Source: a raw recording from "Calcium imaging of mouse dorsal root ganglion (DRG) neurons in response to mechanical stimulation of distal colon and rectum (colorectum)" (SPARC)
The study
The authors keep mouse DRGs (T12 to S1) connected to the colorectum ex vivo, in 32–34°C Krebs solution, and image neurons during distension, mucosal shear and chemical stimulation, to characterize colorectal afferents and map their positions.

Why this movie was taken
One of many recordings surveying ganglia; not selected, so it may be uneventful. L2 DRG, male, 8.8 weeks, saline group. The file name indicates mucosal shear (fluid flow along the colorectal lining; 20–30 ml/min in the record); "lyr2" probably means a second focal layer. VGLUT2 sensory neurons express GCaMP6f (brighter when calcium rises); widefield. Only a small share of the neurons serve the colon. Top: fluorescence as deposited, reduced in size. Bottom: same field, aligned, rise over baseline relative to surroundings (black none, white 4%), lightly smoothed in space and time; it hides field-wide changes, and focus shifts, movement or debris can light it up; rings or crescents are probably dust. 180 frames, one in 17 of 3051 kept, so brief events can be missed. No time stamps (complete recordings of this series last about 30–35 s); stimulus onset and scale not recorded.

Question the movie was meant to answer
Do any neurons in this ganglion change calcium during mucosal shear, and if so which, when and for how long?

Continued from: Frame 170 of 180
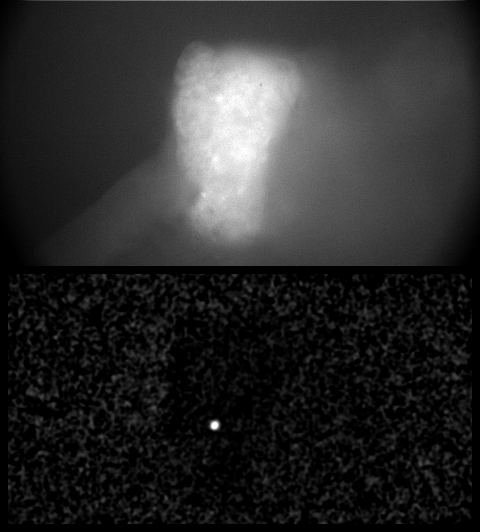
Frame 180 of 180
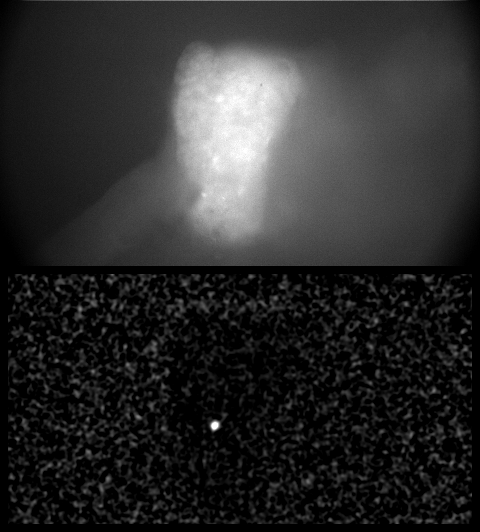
The lower-middle neuron is still firing strongly when the recording ends. Its soma stays at the top of the 4% scale in every view from frame 170 to 180, widest around 175–178 and a little narrower at 180, so firing probably still waxes and wanes, though saturation hides the peaks. The grain across the whole field coarsens at 180, so that last narrowing is not good evidence of decline. If the recording has the usual length, calcium has been raised for about 6 s since frame 147, which needs continuing spikes, given how fast this cell cleared calcium earlier.

No other soma joins in, and no off-tissue patch suggests movement. The movie therefore shows one clearly active neuron, going from bursts to sustained discharge, plus a few weaker, brief candidates early on. A slowly adapting colonic afferent under maintained shear would fit, but so would a spontaneously active cell. Stimulus timing, or repeated trials, would be needed to decide.

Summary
Colonic sensory neurons in the DRG turn mechanical stimulation of their endings into spikes. When spikes invade the soma, calcium enters through voltage-gated channels and GCaMP6f brightens until pumps and buffers clear the load. Times assume a 30–35 s recording.

The ganglion began quiet. From about 4–11 s (frames 22–63), a few somata gave weak candidate signals: a central soma twice (22–25 and 36–42), a flank soma near the strand that rose at 28 and faded only slowly, with a brief neighbour at 30–34, and a soma in the narrow lower end (42–46, 58–63). Recurrent movement makes some of these uncertain.

One lower-middle neuron then dominated. It probably first fired at about 7–8 s (frames 41–43), again at 50–54, repeatedly at 65, 70 and 77, then at 94, 97–98, 103 and 120, and from 146 (about 24–28 s) often enough that calcium stayed high to the end, about 6 s. Most of its jumps were of similar size, close to 4% relative to surrounding tissue, and decayed over about a second, so closely spaced events added up.

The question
The movie answers this partly. At least one neuron clearly changes calcium: the lower-middle soma, above baseline at frames 41–43, 50–55, 65 to about 88, 94 to about 117, 120 to about 132, and continuously from 146 to 180. Frames 98, 103 and 154 show it best, as a compact bright soma with no matching off-tissue patch. The central cell fired twice and is the best of the weaker candidates. The flank cell is small but long-lasting. The lower-end cell is less secure, because its later flickers coincide with small sideways shifts.

In another recording of this ganglion at the same focal plane, probably made during distension, the lower-middle soma showed no response, although the central cell gave a transient and the flank cell was already raised at the start. In earlier work on lumbosacral ganglia, neurons that respond to flow but not to distension were classed as mucosal afferents [PMC6513768]. This cell's pattern would fit, but one recording of each kind is not enough.

The movie cannot show that shear caused any of this, because stimulus timing is missing and spontaneous firing would look the same. Tracing reviewed in that paper puts mouse colorectal somata mainly in T13–L1 and L5–S1 ganglia, so an L2 neuron also needs proof that it serves the colon. Skipped frames could hide brief responses, and the plateau's full duration is cut off.

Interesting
1. The lower-middle neuron goes from separate events to a sustained plateau, yet the plateau is built of jumps like the earlier ones, with sags between. Event timing may therefore change more than event strength. This could mean a growing stimulus, sensitization or a spontaneous rise in excitability. I am confident of the calcium pattern, but unsure of the cause. Longer recordings with logged flow on and off, repeated trials and then block of colonic nerve conduction would separate these.

2. This neuron's jumps are alike from frame 65 to 120, and its different peak heights come mostly from residual calcium. GCaMP6f in intact DRG neurons can resolve single spikes up to about 4 Hz [PMC6513768], so each jump could be one spike or a fixed short burst. I am moderately confident of the equal sizes, since views are sparse. All 3051 frames, or simultaneous electrical recording, would test it.

3. The central and flank cells signal here and in the probable distension recording, while the lower-middle neuron signals only here. The first two could be spontaneously active or broadly tuned, and the third tuned to flow. My confidence is low, with small signals and single trials. Repeated shear, distension and no-stimulus trials, with retrograde labelling from the colon, would show which cells follow which stimulus.

